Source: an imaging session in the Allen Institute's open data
# A neuron whose inputs follow every kind of stimulus, and which itself answers only some

Near the top of layer 2/3 in a mouse's primary visual cortex sits a neuron that a standard test would call unresponsive. Shown 160 drifting gratings, it gave one detectable burst. Yet three quarters of the inputs recorded on its dendrites were tuned to those gratings, many of them sharply. The neuron is far from blind: it burst at the same four scenes of a feature film on all five showings. When that film was shuffled in time, it fell almost silent again, although most of the recorded synapses kept following the screen.

Input and output were watched together. Three different stimuli raised the average glutamate signal at these synapses by nearly the same amount, and one of them made the neuron burst about twenty times as often as the other two. Which inputs arrive together, and for how long, may matter more than their average, although the few dozen in view explain only a small part of the output.

## The system and the experiment

A layer 2/3 pyramidal neuron collects thousands of excitatory synapses, from layer 4, from its neighbours, from the thalamus and from other cortical areas. Each can release glutamate when its axon fires. The neuron weighs this excitation against inhibition and only occasionally crosses its firing threshold.

This cell lay about 110 µm below the surface, and its spiny dendrites mark it as probably pyramidal. It carried a fast green glutamate sensor, iGluSnFR4f, which can report release at single synapses (Nature Methods, 2025, doi:10.1038/s41592-025-02965-z), and a red calcium sensor, RCaMP3. A two-photon microscope followed the cell body and stretches of dendrite in two planes 15 µm apart, at up to about 200 samples a second, for 65 minutes.

Of 77 candidate release sites, 29 behaved like noise and served as controls. Two more duplicated a neighbour, which leaves 46 inputs, a small sample that favours active synapses. Each is treated as one synapse on this cell, although the sensor may also catch glutamate from nearby terminals. Those in the plane of the cell body lay 23 to 67 µm from it. A "burst" here means a rise of at least 25% in the cell body's calcium signal, averaged over a third of a second. It probably reflects several spikes, and single spikes may go unseen.

The mouse, a 100-day-old male, had no task and ran on a disc for 78% of the session. It saw full-screen gratings drifting in eight directions, three clips from the film Touch of Evil, time-shuffled versions of the clips, and "zebra noise", a pattern of shifting black and white bands. Each movie was shown five times, interleaved with the others. Glutamate began to rise about 65 ms after a grating appeared, and responses to repeated movies lined up to within 10 ms. All measurements below come from this one neuron.

## Similar average input, very unequal output

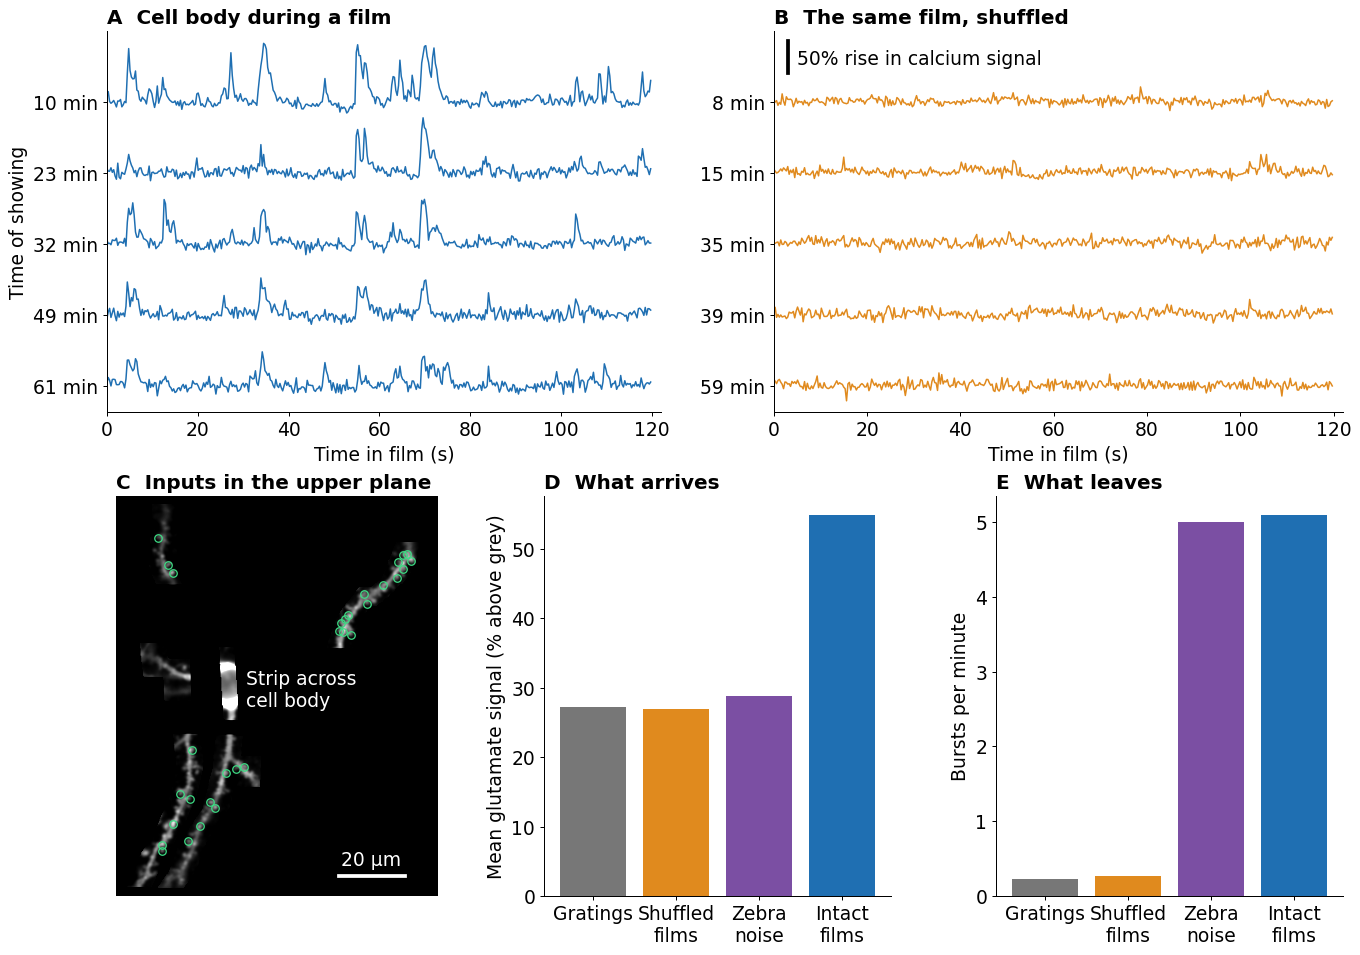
The neuron was sparse. It produced 205 bursts and spent 3% of the session above the burst threshold. A typical burst raised the calcium signal by 40%, and isolated ones decayed with a time constant of about 0.4 s.

Nearly all the bursts belonged to two kinds of stimulus (panel E). Intact films drew 5.1 a minute and zebra noise 5.0. Shuffled films drew 0.27 a minute and the grating blocks 0.23. The two-minute clip evoked 66 bursts over five showings, and its shuffled twin evoked three (A, B). Being a natural film was not enough, since one of the 30-second clips evoked a single burst in five showings.

The synapses were much less choosy. All 46 followed zebra noise more repeatably than chance, 43 followed the intact films, and 38 followed the shuffled ones. Their mean glutamate signal stood 27% above its grey-screen level during gratings, 27% during shuffled films and 29% during zebra noise (D). Intact films raised it further, by 42 to 55% depending on how the resting level is defined, yet drew no more bursts than zebra noise. The noise sites also rose by 21 to 27%, from a lower floor, so part of the increase may be diffuse glutamate.

Running does not explain the gap. The mouse ran for 78% of both the zebra noise and the shuffled films. Nor are bursts movements of the tissue: the red signal of the cell body rose by 34% at their onset, while its green signal changed by 1%. Counting smaller calcium events, down to 15%, shrinks the advantage of intact over shuffled film from about twentyfold to threefold, but many events of that size are noise. With no threshold at all, the calcium signal correlated at 0.61 between showings of the intact films and at zero between showings of the shuffled ones.

Other work finds that only about half of mouse visual cortical neurons respond to gratings, and fewest at the top of layer 2/3 (O'Herron and colleagues, eNeuro, 2020). This cell shows that such silence need not mean a lack of visual input. A high firing threshold, or inhibition that rises along with the excitation, could keep it quiet.

## Shuffling breaks long barrages into flickers

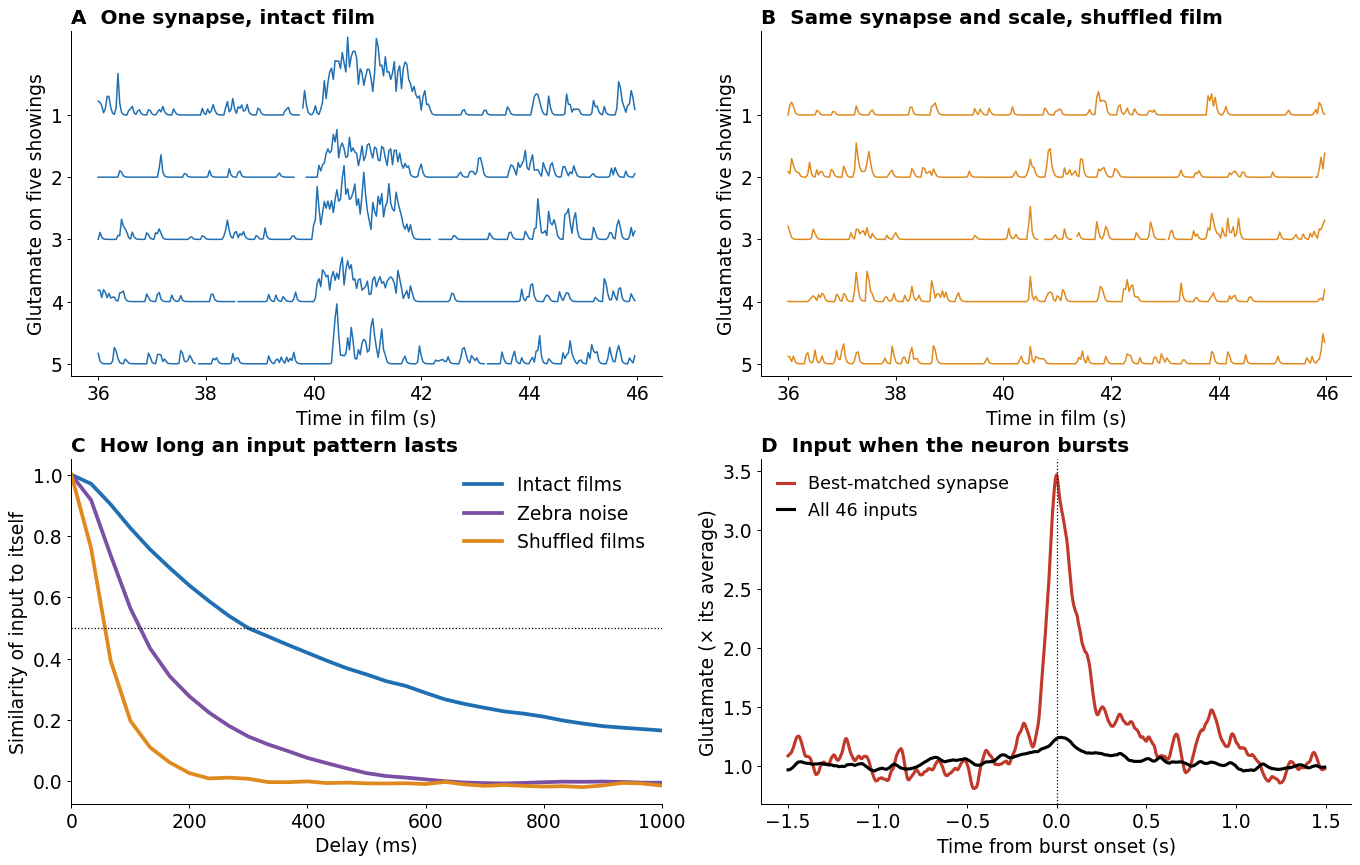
During an intact film a synapse could release glutamate in a barrage lasting one or two seconds, at the same point in each showing (A). During the shuffled film the same synapse gave brief pulses (B). Across the inputs, the repeatable part of the signal lost half its resemblance to itself in 300 ms during intact films, 116 ms during zebra noise and 57 ms during shuffled films (C).

Single inputs also had less pronounced favourite moments. The median input was 4.1 times as active in its best 5% of zebra noise as in its quieter half, with those moments chosen on other showings. The figure was 3.6 for intact films and 2.1 for shuffled films.

Brief, scattered pulses add up poorly. Over half-second windows, the stimulus-driven swings of the summed input were 30% of the grey-screen level for intact films and 16% for zebra noise, but only 8% for shuffled films. So zebra noise and shuffled film had the same mean, and zebra noise had swings twice as large.

Large, slow swings were not sufficient, however. The short intact clip that drew a single burst had swings as large and as slow as the other films. When the summed input stood more than 50% above grey for half a second, a burst began in 7 to 8% of cases during zebra noise and intact films. It did so in none of 275 such cases during shuffled films, and none of 71 during gratings.

The neuron may need particular inputs to stay active for something like a tenth of a second, perhaps to recruit slow NMDA-receptor currents or to outlast the inhibition that follows each change of image. That is a guess, as neither voltage nor inhibition was measured. Part of the loss probably occurs upstream, because the inputs themselves were less repeatable under shuffling. Their median correlation between showings was 0.09, against 0.14 for intact films and 0.21 for zebra noise. Nothing here requires the neuron to recognise the order of frames.

## A few inputs share the neuron's taste

When a burst began, the summed input peaked only 24% above its average (D, above). Individual inputs differed widely. Of the 46, 24 were positively correlated with the cell body's calcium and none was reliably negative, but the median correlation was just 0.06.

One synapse, whose light partly mixes with a close neighbour's, stood out. It reached 3.5 times its average at burst onset, and was halfway there about 55 ms beforehand. It was the best match to the cell body in both zebra noise and film, with an overall correlation of 0.29. That exceeds the 0.19 achieved by the plain sum of all 46 inputs. A weighted sum, tested on stretches of movie not used to set the weights, reached 0.33. The noise sites and running speed predicted nothing.

Even this synapse did not command the cell. Its largest releases were accompanied by burst-level calcium 24% of the time during intact films and 16% during zebra noise, about four times the chance rate, but only once in 89 cases during shuffled films. It therefore seems to share some of the neuron's preferences without being able to trigger a burst alone. Beyond it, the ranking of inputs in zebra noise said little about their ranking in film (rank correlation 0.19, not significant).

Cortical neurons with similar responses are known to connect preferentially, and this synapse may come from such a partner. Correlation does not measure synaptic strength, though, and the sample explains only about a tenth of the variance in the output. In the 200 ms before a burst, summed glutamate was no higher than at the same movie moment in other showings. What tipped the cell over on a given showing lay mostly out of view.

## Sharply tuned inputs add up to a blunt total

Thirty-five inputs were both excited by gratings and sensitive to their direction. Their median orientation selectivity was 0.88 on held-out trials, on a scale where 1 means no rise above the grey-screen level for the perpendicular grating. Fourteen responded at least three times as much to one direction as to its opposite.

They did not agree with each other. The four orientations were preferred by 14, 6, 7 and 8 inputs, a bias within the range of chance. Every direction raised the summed signal, by between 14 and 38%. Timing evened out too. Twenty-six inputs pulsed in step with the passing stripes, twice a second, but at different points in the cycle. The median tuned input swung by 61% of its mean at its best direction, whereas the sum swung by 4 to 22%. A grating thus supplies a modest, fairly level drive, which may be why it fails. Suppression by a full-screen pattern could also contribute, and only one stripe width and speed were tried.

Neighbours were no more alike than strangers. The movie responses of inputs 2 to 10 µm apart correlated at 0.02, and those of more distant inputs at 0.03. One branch carried seven of the 14 inputs that favoured the commonest orientation, but grouping by branch was not significant overall. Sites closer than 2 µm were more similar, at about 0.2, but at that range their light mixes. Earlier mouse work likewise finds no local clustering by orientation, although it does find clustering by receptive-field overlap (summarised by Kirchner and Gjorgjieva, Nature Communications, 2021). Receptive fields were not mapped here.

## Some inputs fade while others grow

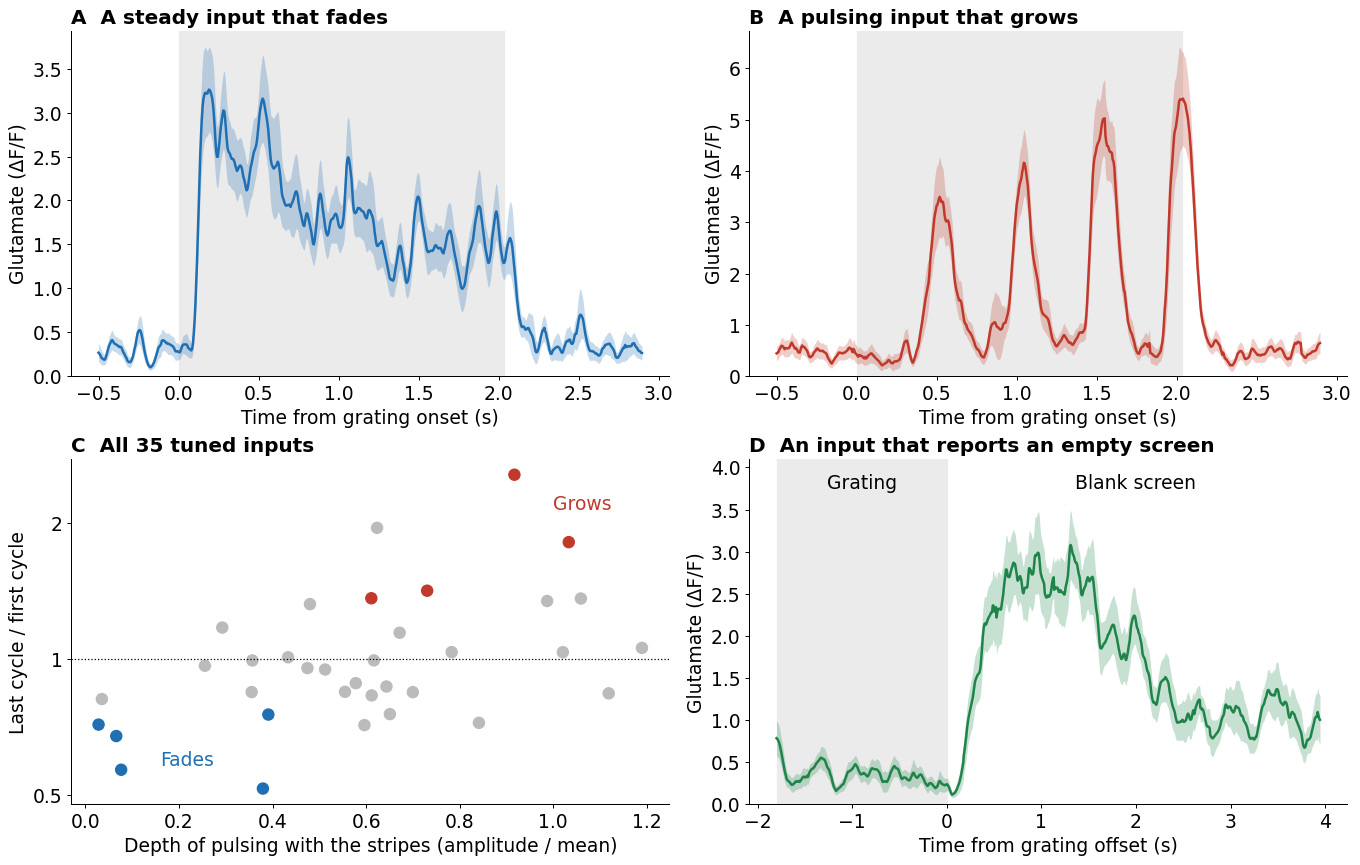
Within a two-second grating, inputs to this one neuron changed in opposite directions. Five faded significantly, ending at 52 to 75% of their first-cycle signal (A). Four grew, to between 1.4 and 2.6 times their starting level (B). The rest changed too little to be sure. The tendency was a stable trait of each input, with a rank correlation of 0.66 between separate halves of the trials.

Inputs that released steadily through the grating, as complex cells fire, seemed likelier to fade than those that pulsed with each stripe, as simple cells do (C, significant changes in colour; rank correlation about 0.4). But all five fading inputs lay on one branch, and the three steadiest sat within about 3 µm of each other, preferred the same direction and may share light. Counting those three once, or leaving out the first half second, left no significant relation. Pulsing inputs as a group neither grew nor faded, so a general link with the style of response is not established.

The total changed little. The summed signal dropped by 8% from the first cycle to the second and then stayed flat.

Over ten-second gratings, pyramidal cells in mouse visual cortex are known to divide into depressing and sensitising types, according to the balance of inhibition they receive from parvalbumin and somatostatin interneurons (Heintz and colleagues, Nature Communications, 2022). Here fading and growing signals converge on a single cell. They may be inherited from the firing of such presynaptic neurons, or may arise from depression and facilitation at the terminals. Glutamate alone cannot separate the two.

## One synapse reports that the screen has emptied

One input worked in reverse (D). Gratings of every direction pushed it down to nearly the level of the noise sites, with half of the fall complete in about 105 ms. When the grating ended, its signal climbed to seven times its level during the grating, getting halfway in 275 ms. It was higher after the grating than during it on 139 of 142 trials, and did not weaken between the two halves of the session.

This was partly a rebound. When the screen stayed blank, the signal sank by the fourth second to about 40% of its early level. Zebra noise held it down almost as well as gratings did. A second input, on another branch, was a hybrid. Six directions suppressed it and it rebounded within about 100 ms, but the remaining two drove it in growing pulses.

Cells that are suppressed by contrast are known in the mouse retina, thalamus and visual cortex (Jacoby and Schwartz, Frontiers in Cellular Neuroscience, 2018). The first input probably comes from such a cell, though its origin is unknown. It suggests that this signal reaches a superficial cortical neuron as excitation, on the same branch as ordinary tuned inputs. It was unrelated to the neuron's bursts during movies.

## The input is more repeatable during running

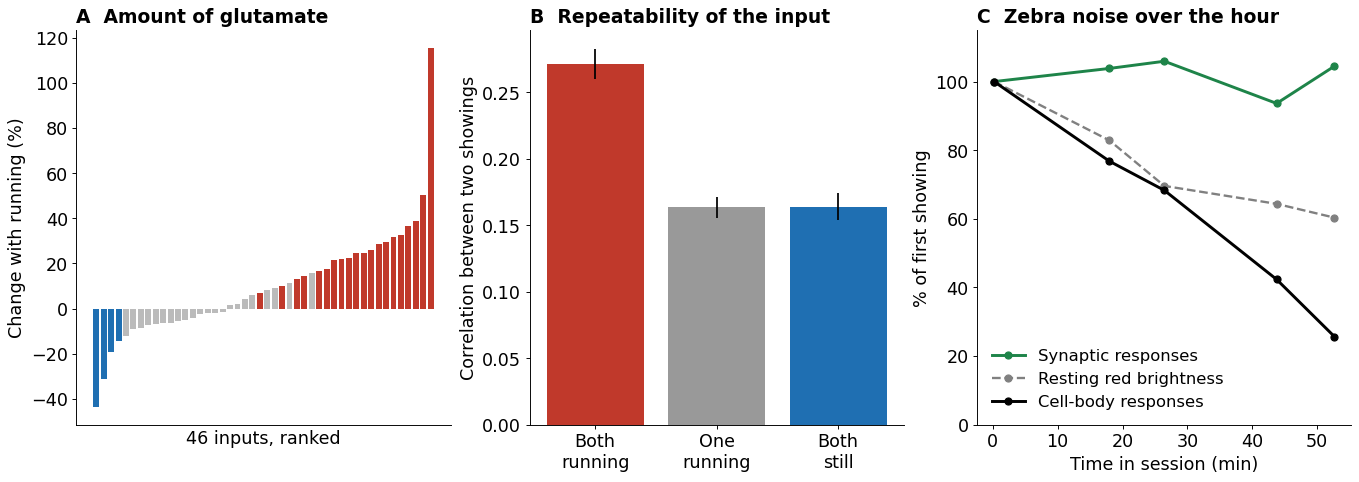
This mouse was a fast runner, with a median speed of 51 cm/s when moving. At matched movie moments, the summed glutamate signal was only about 8% higher during running, and even the noise sites rose by 4%. The small total hid larger individual effects (A, significant changes in colour). Twenty inputs increased and four decreased, with extremes of a doubling and a fall of about 40%. Single noise sites shifted by up to about 30%, so the smaller changes are uncertain.

The clearer change was in repeatability (B). When the mouse ran during both showings of the same second of movie, the two patterns of input correlated at 0.27. When it was still for one or both, they correlated at 0.16. Tissue movement during running should have had the opposite effect. The last four minutes, spent mostly at rest, contributed strongly, but without them the difference remained, at 0.26 against 0.19 to 0.20.

Running is known to raise visual response gain in both thalamus and cortex, so the axons probably arrive already modulated. Arousal, pupil size or a steadier gaze could each be the real cause, and no eye measurements were available. The cell body did not simply follow. Its calcium signal was higher with running during zebra noise but not during films, and it answered its four favourite scenes whether the mouse ran or rested.

## The calcium signal wanes over the hour while the input holds

Zebra noise evoked 48 detectable bursts on its first showing, then 27, 23, 19 and 6. The cell body's response at its preferred moments fell to 26% of its starting size (C). The inputs showed no such decline. Their responses at their own preferred moments stayed between 94 and 106% of the first showing relative to their current resting brightness, and grew by about a quarter in absolute terms. Their pattern did not drift either: the first showing resembled the last, 53 minutes later, as closely as it resembled the second (correlations of 0.26 and 0.25).

It is tempting to call this habituation arising within the neuron or its inhibitory partners. But the cell body's resting fluorescence fell over the same period, by 40% in red and by a third in green, and its responses to the long film also shrank, to 40% of their first size. Bleaching of the calcium sensor against a fixed background, or a slow shift of focus, could produce much of this without any change in firing. The firm conclusion concerns the input: five showings over an hour did not wear down the sampled excitation. The neuron's selectivity is not a product of the decline, because in the first 25 minutes it already gave 114 bursts to zebra noise and intact films, and two to everything else.

Taken together, this neuron receives a dependable and varied supply of visual signals, most of which pass without a detectable reply. Its bursts may mark the rare moments when a suitable subset is active together, though most of that subset, and all of the inhibition, went unrecorded. Whether other silent cells at the top of layer 2/3 work in the same way is a question that one neuron cannot settle.

